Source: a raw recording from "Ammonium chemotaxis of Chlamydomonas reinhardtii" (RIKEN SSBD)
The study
Cells washed into ammonium-free medium lie about 2 mm deep in a 100 mm dish between two 20 mm agarose blocks, one with 21 mM NH4Cl and one with none. The collection compares wild-type strains, motility, phototaxis and ammonium-transport mutants, and AGG1 transgenic lines, mostly as still photographs; this is one of two dish time-lapses.

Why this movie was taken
It follows one algae dish continuously beside a dish tracing diffusion. Right: live algae (strain CC-124, inferred); green is their own pigment and reflects local cell density. Left: a cell-free dish with the pH indicator bromophenol blue (purple at higher pH), used to trace diffusion from the source block; it does not measure ammonium in the algae dish. Each dish has blocks at top and bottom from the start. The source is inferred to be the bottom block, and assumed to be on the same side in the algae dish. Colour view from above; the published protocol uses 10^6 cells/ml and even white light. 287 frames, reportedly 5 min apart, about 23.8 h, no clock. About 450 µm/pixel (estimated). The small compressed movie was enlarged 2x: single cells are not resolved, bright glare is reflected light, and cells can divide during the assay.

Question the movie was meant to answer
Does the distribution of algae in the dish change over a day with an ammonium source present, and if so where and when, compared with the spread of the dye?

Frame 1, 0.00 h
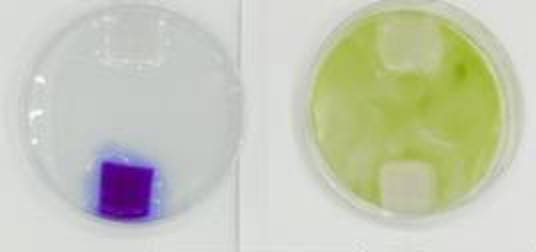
The dish holds a population of *Chlamydomonas*, single-celled green algae that each swim by beating two flagella and carry one large chloroplast, so their chlorophyll shows where cells are dense. Ammonium is a preferred nitrogen source, taken up through membrane transporters, and cells washed free of it should be ready to use it. From other work, these cells swim at tens to about 100 µm/s (a CC-124 culture averaged 40 [PMC7006616]), so they could cross the dish within hours if their swimming were biased. The slow step is more likely the spread of ammonium from its block, which sets up the gradient they might sense. The blank block controls for attraction to agarose itself, and the cell-free dish gives a rough guide to spread from a block, although ammonium, being smaller than the dye, should diffuse faster.

At the start, the algae occupy the whole dish, with no dominant accumulation at either block. Their density is uneven: there is a dense patch near the blank block, paler areas toward the dye dish and slightly deeper green around both blocks, and the blank block itself already carries a faint tint, perhaps from cells in a film of liquid. Pouring, swimming-driven convection or glare could explain this mottling, so it is not yet evidence of chemotaxis. Dye already forms a narrow halo around its block, so release began before or at this first frame, while most of that dish remains clear.

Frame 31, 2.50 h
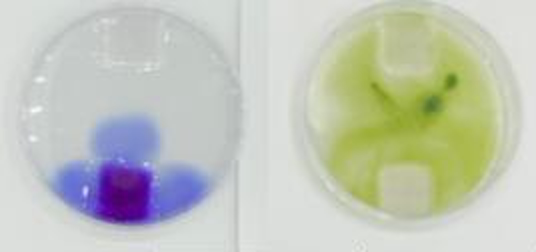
The algae are gathering into dense local groups, but not at the presumed ammonium source. The initial patch beside the blank block stretches into a streak within about half an hour. By 1.25 h it is resolving into two foci, which become compact and dark by 2.5 h. From about 1.7 h a second streak sharpens on the block's other side, and a broad band crosses mid-dish as the margin facing the dye dish and the blank-block half pale. Pigment lost in some places while gained in others points to cells moving, not dividing. Bioconvection, in which upward-swimming cells collect and sink in plumes, probably contributes, as might phototaxis or uneven light; the foci alone do not show chemotaxis.

Dye now reaches roughly one block width from its source in rounded lobes, and the central lobe is already at mid-dish. A flow-free assay fitted dye spread fast enough to cover much of this distance [PMC11621555], but that value is high for a small dye, and separate lobes with sharp fronts suggest that slow liquid flow helps carry it. Flow may carry ammonium too, so the dye dish reports transport rather than diffusion alone.

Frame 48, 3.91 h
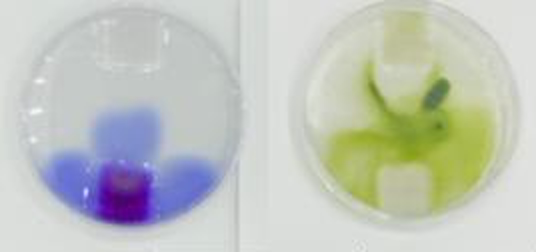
The algae are now leaving the blank-block half, the first dish-wide shift in the direction expected for attraction to ammonium. The margin facing the dye dish clears first, then the opposite side; by 3.9 h that half holds only about 30% of the dish's visible pigment, down from nearly half, while the source half stays green behind a fairly sharp mid-dish edge. Loss on one side with retention and mid-dish thickening on the other fits net migration better than pigment loss. Yet cells are not concentrating tightly around the source block, and flow or phototaxis could also produce this asymmetry; CC-124 is known to swim away from light [PMC8309459], so shade could steer it.

Not all cells join the retreat. The two foci merge into one dense rod by about 3.5 h, and the opposite streak lengthens and darkens, both beside the blank block. These cells are probably held by bioconvection or have settled. The faint tint over the blank block also outlasts the clearing of the liquid around it, so some cells probably remain above or below the agarose. A mid-dish mass thickens, with a small new focus by 3.9 h.

The dye lobes advance only a few millimetres, and cells leave liquid that no visible dye has reached.

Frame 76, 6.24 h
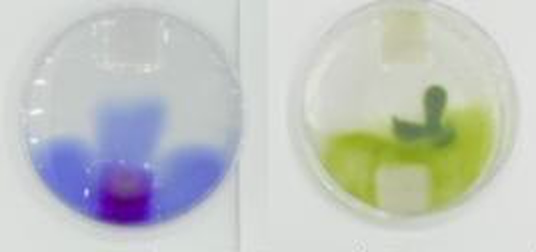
The algae finish clearing the blank-block half, which now holds little more than a tenth of the visible pigment, and the dense groups left there consolidate toward mid-dish. The streak nearer the dye dish shortens from its blank-block end while new foci appear at its mid-dish end by about 4.5 h. These grow into a compact mass that joins the rod by about 6 h. The streak's tip shifts about one block width in 2.3 h, a few µm/s and far below swimming speed, so this is slow collective drift, probably biased swimming combined with bioconvection. Its retreat corrects my suggestion that those cells had settled, although the rod's far end hardly moves and may still be held. The tint over the blank block is fading too, so cells are probably leaving it.

The source half deepens in green, mainly on the side farther from the dye dish, yet its mid-dish edge stays almost fixed. Cells have thus sorted to one side without closing in on the source block, perhaps because ammonium there is already above a threshold; light or flow could also hold this boundary. The dye's side lobes broaden and its central lobe creeps forward, while the algal edge hardly follows.

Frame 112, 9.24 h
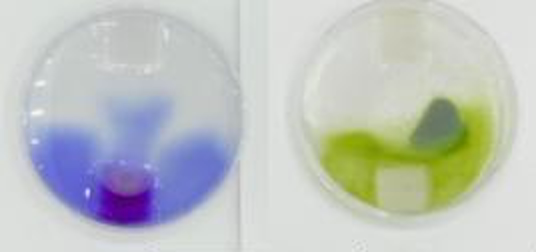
The dense algae are pulling together into one body: the two arms of the mid-dish group thicken at their junction, the angle between them fills in by about 8.2 h, and by 9.2 h a single rounded wedge remains. Its footprint does not clearly grow, so existing cells are probably rearranging rather than multiplying. The end nearest the blank block retreats roughly 5 mm, so my suggestion that it was held in place was wrong. At under 1 µm/s, this is again slow collective drift, plausibly plumes merging under bioconvection, with any ammonium bias weak or indirect.

The remaining cells hold their mid-dish boundary and deepen along it, forming a darker band past the source block and around the wedge's outer margin. They still do not crowd the block, so the population may be settling at a preferred concentration, or where light or flow confines it.

The dye's side lobes spread while its central stem narrows and fades. Diffusion alone should broaden it, which strengthens the case for liquid flow, at least in that dish.

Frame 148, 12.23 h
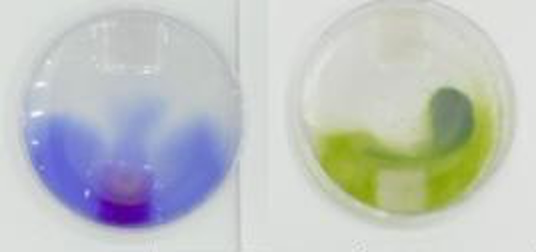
The dense mass reverses part of its earlier course: it drifts toward the dish margin farther from the dye dish and slightly back toward the blank block. Its inner corner, which pointed at the source block, withdraws first, and the wedge rounds into an oval by about 11 h. Its centre shifts some 7 mm in 3 h, about 0.7 µm/s. Its footprint grows by roughly a third as the dark band along its outer margin merges into it, so neighbouring cells are probably joining it and division need not be invoked. Simple attraction to the source does not predict this direction; a circulating flow or plume could carry the group, and cells may also be responding to oxygen or light.

The looser cells still hold the source half, and at the midline their edge retreats about 7 mm toward the source block. Past the block, their band draws into a narrow dark strand joined to the mass, probably cells collecting where flows converge. The population now reaches higher along the walls than at the midline. The dye's side lobes likewise creep up the walls while its central stem fades, so similar flow may shape both dishes, and perhaps ammonium's spread.

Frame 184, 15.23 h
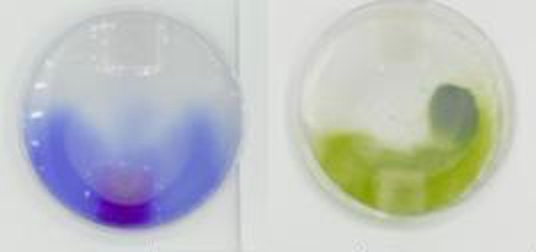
The dense mass is starting to loosen at its source-facing end, and some algae now appear to occupy the source block itself. The mass drifts another 2-3 mm toward the far margin, slower than before, while its lower inner end pales. Over the same hours the narrow strand past the block widens into a diffuse veil, so cells are probably leaving the mass and strand and spreading into the liquid between them, as weakening convergent flow or renewed dispersal would allow. The mass's core looks greyer, but a pale disc with a sharp edge, probably lid condensation, now overlies the dye dish, and the same haze here would explain the greying without chlorophyll loss.

The source block gains a green tint that builds gradually from about 12 h and levels off near 15 h, deepest near its centre, while the blank block stays pale. This is the most source-specific change so far, but cells could be in a liquid film above or below the agarose, carried there or dividing there.

The loose population's outer boundary barely moves. The dye's central lobe fades more than the haze alone would explain, again favouring flow over diffusion alone, whereas the apparent narrowing of its side lobes into wall bands largely follows the edge of the disc.

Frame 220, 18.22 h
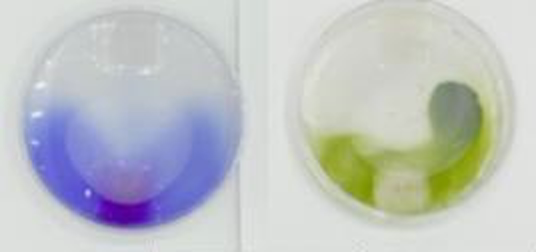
The algae lose their brief foothold on the source block. Its green tint shrinks to a central patch by about 16.5 h and is mostly gone by about 17.5 h, while cells in the flanks beside the block deepen slightly. Cells probably left a liquid film above or below the agarose, by swimming or being carried, since division or entrapment would not reverse this fast. This weakens my reading of the tint as a source-specific response: at best it was transient, perhaps ending as the block lost ammonium.

The veil past the block also thins, leaving the loose population split into two denser flanks. The dense mass, however, regains its paled source-facing end, tapers into the veil like a comma and covers about a fifth more area, so its loosening was not lasting dispersal. Its core barely shifts.

The dye likewise fades along the midline while persisting along the walls, so circulating flow may be gathering cells sideways. Condensation haze over the centres exaggerates this contrast, and light or ammonium preference could contribute to the cells' split.

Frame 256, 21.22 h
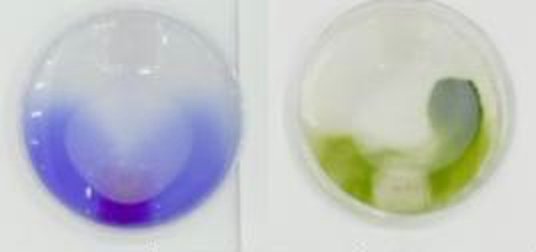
The dense mass is losing its source-facing tail while its outer edge, away from the presumed ammonium source, grows more distinct. A thin dark rim begins to show along its wall-facing shoulder around 19-20 h and is sharp by 21.2 h, as the tail pales and the edge facing the blank block creeps about 2 mm toward it. The rim lies where a smooth arc ends, continuous with the inner edge of the neighbouring flank, and a similar arc crosses the dye dish. Probably the rim is the strip of the mass beyond a condensation haze that greys the rest, so cells may be extending outward past the haze rather than packing against a flow boundary. Settling or a response to light or oxygen could move them outward, but attraction to ammonium alone does not predict this direction. The tail's recovery, which I took as a sign that loosening had not lasted, was itself temporary.

The veil past the source block thins further to a faint strand, as the flanking cells remain dense with little shift in their outer boundary. The block itself is not recolonised. The dye pattern barely changes, so the cells' rearrangement within the mass has no matching advance in the dye.

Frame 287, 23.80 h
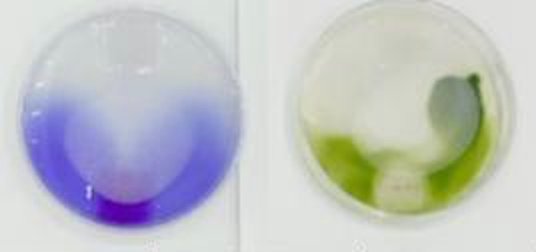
The dense mass keeps moving cells outward, away from the presumed source. A dark green knob emerges at its corner nearest the wall and the blank block by about 22 h, then grows to a few millimetres by 23.4 h, while the source-facing tail pales. This speed fits collective drift better than division; circulating flow or a response to light or oxygen could drive it.

The knob looks fully pigmented, whereas the core is grey up to a smooth arc, and a similar pale disc overlies the dye dish. Lid condensation probably veils both dishes, so some of the central fading is optical, but the knob expands into liquid that was clear before and is a real spread of cells.

The flanks hold with the liquid around the blank block clear, so the main sorting, complete by about 6 h, persists to the end. The mass's outward course has nevertheless put about a quarter of the visible pigment back on the blank-block side of mid-dish, up from little more than a tenth at 6 h. The overall pattern is consistent with attraction to ammonium, but the off-source mass, lack of sustained crowding on the block and only partial match to the dye leave chemotaxis unproven here.

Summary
*Chlamydomonas* cells swim with two flagella and can bias their swimming toward nutrients, light or oxygen, while bioconvection can gather them into plumes. Here the algae begin spread unevenly through the dish. By 2.5 h they form dense foci near the blank block, and between about 2.5 and 6 h most leave that half, whose share of the visible pigment falls from nearly half to little more than a tenth, and occupy the source half up to a mid-dish boundary. The speed, with loss on one side and retention or gain on the other, fits migration better than division or pigment loss.

Dense streaks and foci merge into one mass by about 9 h, which enlarges as neighbouring cells join it and drifts toward the far wall and back toward the blank-block side. A darker knob appears at its outer corner by about 22 h. The looser cells keep to the source half, thinning past the block and persisting as two flanks. Meanwhile the dye spreads as three lobes, the central one later fading while the side ones climb the walls, probably helped by liquid flow. Ammonium itself is never seen.

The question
The distribution clearly changes, so the descriptive question is largely answered; whether ammonium caused it is only partly addressed. The 0.00 and 3.91 h frames show much of the shift toward the presumed source half, and 12.23 to 23.80 h show the loose cells staying there. The algae do not crowd stably onto the source block, and the dense mass stays off-source, returning about a quarter of the pigment to the blank half by the end.

Timing matches the dye only in part: its central lobe reaches mid-dish by 2.5 h, before most of the clearing, but side dye takes until roughly 9-12 h, and cells clear from liquid that no visible dye has reached. Faster ammonium spread could explain this, but so could light or flow. CC-124 is known to swim away from light [PMC8309459]. In a flow-free lane assay, wild-type CC-125 gathered at the ammonium end with a response peaking near 6 h, and phototaxis mutants still responded [PMC11621555], so the timing here is plausible for chemotaxis. With one algae dish, no ammonium-free control and an inferred source position, chemotaxis is supported but unproven.

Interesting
1. A minority of cells form a mass that persists for many hours away from the source. They may be trapped by bioconvection, responding to light or oxygen, or have lost motility. In the collection's other time-lapse (strains unmarked), one dish forms similar foci with neither block favoured, and a knob also grows from one of them, so such masses need not depend on ammonium. The mass is certain, its cause uncertain. Sampling it for motility and viability, with non-swimming mutants and rotated lighting, would help.

2. Late in the movie the algal flanks and dye both thin at the midline. Shared flow could shape nutrient delivery and cell position. My confidence in the resemblance is only modest, because condensation probably veils both centres and exaggerates wall bands in the dye; the fading of the dye's central lobe exceeds that haze. Tracer beads in unfogged, temperature-controlled dishes would test this.

3. Both blocks carry green for a time: the blank is faintly tinted from the first frame and loses it over about 4-10 h, and the source gains tint from about 12 h and loses it by about 17.5 h. Cells may enter films around agarose regardless of ammonium; in one dish of the other time-lapse both blocks stay green. This weakens any source-specific reading. My confidence is modest; side-view microscopy and two blank blocks would test it.

